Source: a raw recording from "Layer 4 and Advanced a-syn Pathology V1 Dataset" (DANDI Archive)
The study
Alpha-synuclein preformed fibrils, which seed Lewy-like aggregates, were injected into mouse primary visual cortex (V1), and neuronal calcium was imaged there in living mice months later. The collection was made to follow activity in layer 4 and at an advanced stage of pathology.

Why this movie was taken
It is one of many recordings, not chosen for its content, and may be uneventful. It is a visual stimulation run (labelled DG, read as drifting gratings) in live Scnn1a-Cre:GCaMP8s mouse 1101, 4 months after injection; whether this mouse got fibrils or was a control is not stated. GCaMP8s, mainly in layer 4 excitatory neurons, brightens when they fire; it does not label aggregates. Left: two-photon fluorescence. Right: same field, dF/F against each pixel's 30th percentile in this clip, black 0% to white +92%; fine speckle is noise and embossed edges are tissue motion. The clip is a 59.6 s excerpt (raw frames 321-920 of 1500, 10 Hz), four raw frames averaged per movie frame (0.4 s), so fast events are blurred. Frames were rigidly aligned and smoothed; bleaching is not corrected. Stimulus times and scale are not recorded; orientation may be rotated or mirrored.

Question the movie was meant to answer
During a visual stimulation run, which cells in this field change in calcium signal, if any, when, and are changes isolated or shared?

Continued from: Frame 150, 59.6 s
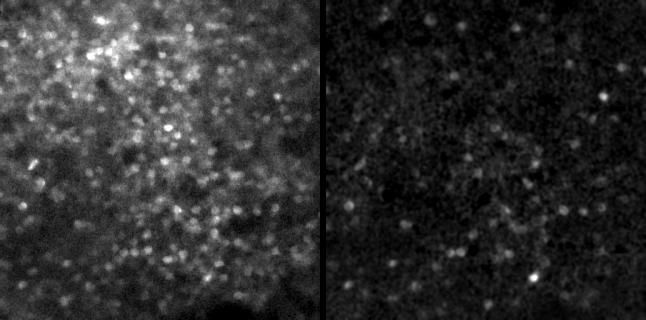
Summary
Layer 4 excitatory neurons in V1 receive thalamic and local glutamatergic input. When that input makes them spike, calcium enters and GCaMP8s brightens, then fades as calcium is cleared. Here the network alternated between near silence (for example 10.0, 18.4, 26.4, 39.2 and 57.6 s) and some twenty shared rises, most about a second long and a few lasting several seconds. Most rises came with strong firing in a small, shifting subset of somata.

About half a dozen lower-field cells switched on together near 13.6 s, in the largest field-wide rise of the clip. Activity moved to the densely labelled side at 21.2 s and back to the lower field by 22.0 s. A scattered set fired at 28.4 s and was partly re-engaged at 30.8-31.2 s. Different members of the dense patch led at 44.4 and 51.6-52.0 s. A mid-field cluster followed at 53.6-54.0 s, and a broad, weak activation with one dominant soma closed the clip at 59.6 s. Signal between somata probably reflects weak activity in many fine processes and out-of-focus cells. Defocus clearly distorted the rises at 10.8-12.8 s; elsewhere the dark, cell-sized spots hardly lost light and are more likely silent somata.

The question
The movie answers this partly. It clearly shows that many scattered somata change, at different times, and that both isolated and shared changes occur. Single-cell activity is clearest in the field-edge soma that doubled its signal at 19.2 s while the rest was quiet, and in the neighbours that took over from one another at 8.4-9.2 s. Shared recruitment is clearest at 13.6-14.4 s; 28.4 and 52.0 s show two largely different active sets. The field-wide signal recurred slightly more regularly than chance, every 3.4-3.9 s. A grating run in another mouse showed a clear 4.0 s rhythm that one spontaneous run lacked, so some rises may follow the stimulus. Two other recordings of this mouse lacked it, however. Without stimulus times, grating responses cannot be separated from spontaneous or arousal-related activity. Without treatment status, nothing can be attributed to alpha-synuclein.

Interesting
1. Some somata stayed bright far longer than others took to fade. One lower-field soma held more than twice its resting signal from 12.8 to 16.8 s, whereas the isolated cell at 19.2 s lost half its gain in about 1.2 s. Sustained spiking is my favoured reading, with moderate confidence; slow calcium clearance is possible. Faster imaging with cell-attached recording would separate them, and comparing fibril with control mice would test a link to pathology.

2. The dense patch was engaged through different members at 44.4 and 52.0 s, and close neighbours fired in sequence at 8.4-9.2 and 53.2-53.6 s. Intermingled cells with different tuning could explain this. I am fairly sure of the turnover but unsure of its cause; aligning repeated trials to grating direction and onset would test it.

3. Some diffuse rises coincided with tissue movement (10.8, 40.4 and 52.4 s). In other work locomotion increases excitatory responses in mouse V1 during visual stimulation, layer 4 included [PMC5030095], so arousal might drive the network, or displacement might create part of the signal. Confidence in a neural link is low to moderate, because cell bodies kept their light in most rises outside 10.8-12.8 s. Tracking running and pupil size alongside a calcium-insensitive fluorophore would test it.

